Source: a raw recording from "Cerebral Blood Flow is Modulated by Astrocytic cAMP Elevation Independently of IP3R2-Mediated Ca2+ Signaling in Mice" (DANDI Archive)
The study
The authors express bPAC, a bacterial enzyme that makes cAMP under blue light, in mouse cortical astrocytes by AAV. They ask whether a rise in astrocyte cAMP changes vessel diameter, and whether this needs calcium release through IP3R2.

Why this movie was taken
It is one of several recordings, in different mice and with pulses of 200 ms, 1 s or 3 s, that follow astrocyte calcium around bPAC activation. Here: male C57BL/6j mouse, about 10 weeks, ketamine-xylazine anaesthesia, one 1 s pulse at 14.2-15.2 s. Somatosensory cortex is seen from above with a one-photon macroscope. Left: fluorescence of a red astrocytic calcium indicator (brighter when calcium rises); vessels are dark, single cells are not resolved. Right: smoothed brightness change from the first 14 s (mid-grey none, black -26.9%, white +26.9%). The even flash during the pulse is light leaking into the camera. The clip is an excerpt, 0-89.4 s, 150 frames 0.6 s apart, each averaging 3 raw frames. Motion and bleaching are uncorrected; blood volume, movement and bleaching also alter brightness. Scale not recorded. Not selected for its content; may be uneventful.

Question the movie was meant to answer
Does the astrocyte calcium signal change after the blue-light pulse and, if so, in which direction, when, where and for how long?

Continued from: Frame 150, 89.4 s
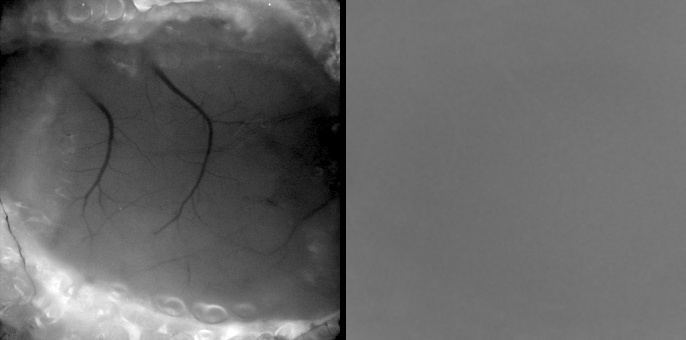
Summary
Astrocytes link synapses and vessels, and calcium is one of their main internal signals. bPAC makes cAMP in them under blue light, bypassing receptors. For 14 s the population held resting calcium. The 1 s pulse flooded the camera with light, but the signal then grew in the dark: 5-9% above baseline at 15.6 s, 10-17% at 16.2 s and 14-24% at 16.8 s. It peaked near 18 s at about 17% beyond the larger trunk and 28% around the smaller one, with no visible wave, as if many cells responded in parallel. Cyclic AMP probably promoted calcium release from the endoplasmic reticulum, though the source is not shown. From 19.8 s calcium fell roughly exponentially, with a time constant of about 4-5 s, as expected if pumps remove it in proportion to what remains. It was nearly back by 28 s and, apart from a 1-2% tail in the strongest responders, at rest by 39 s. A slow drift followed, to about 4% below baseline around the smaller trunk and 2% beyond the larger one, probably largely bleaching. No vessel changed calibre measurably; one fine vessel crossing between the trunks looked slightly darker than expected from about 20 to 30 s, perhaps a small dilation.

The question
Yes: the astrocyte calcium signal rises. It is above baseline by 15.6 s, climbs through 17.4 s, peaks about 3 s after the pulse, and is largely over within 15-20 s (19.8-39.0 s frames). It covers the visible cortex, strongest around the smaller trunk, between the trunks and near the window edge. Companion recordings, including two from this mouse, rise too. The movie answers direction and timing clearly, but location only partly, because the rim also brightens, by up to 17%, and cells are unresolved. The flash hides the true onset; clipping of the map is limited mainly to the tissue around the smaller trunk. The late dip (61.8-89.4 s) is not good evidence for a calcium decrease. Without controls, dependence on cAMP or IP3R2 is not tested.

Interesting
1. Calcium falls within 5 s of the pulse and halves within about 4 s of its peak, whereas in neurons cAMP made by bPAC takes about 10 s to halve (PMC8522238). IP3R2 desensitisation or store depletion could end the response. Moderately sure of the mismatch, unsure of the cause. Test: image cAMP and ER calcium together, and give paired pulses at different intervals.

2. The late signal copies the response map, first as a small excess (39.0 s) and then, after a crossover near 62-65 s, as a deficit (84.6 s). Bleaching that follows indicator content could explain most of the deficit, since the drift before the pulse was steeper in the same tissue; a slow calcium tail followed by an undershoot, or blood volume, is the alternative. In another recording from this mouse, with a 200 ms pulse, the signal fell to about 7% below baseline by 63 s, faster than its earlier drift, and then levelled off, which plain bleaching does not fit well. Sure of the pattern, unsure of the cause. Test: record without a pulse, and add a calcium-independent reference channel.

3. The cortex rises almost synchronously, without a wave, though the centre leads the window margin by about half a second and clears about a second sooner. Direct activation of each cell is likely, perhaps with more blue light in the centre, but light reaching the retina could also trigger noradrenaline release, though anaesthesia makes this less likely. Moderately sure of the lead at 0.6 s resolution. Test: illuminate a small spot, shield the eyes, block adrenergic receptors and image faster.

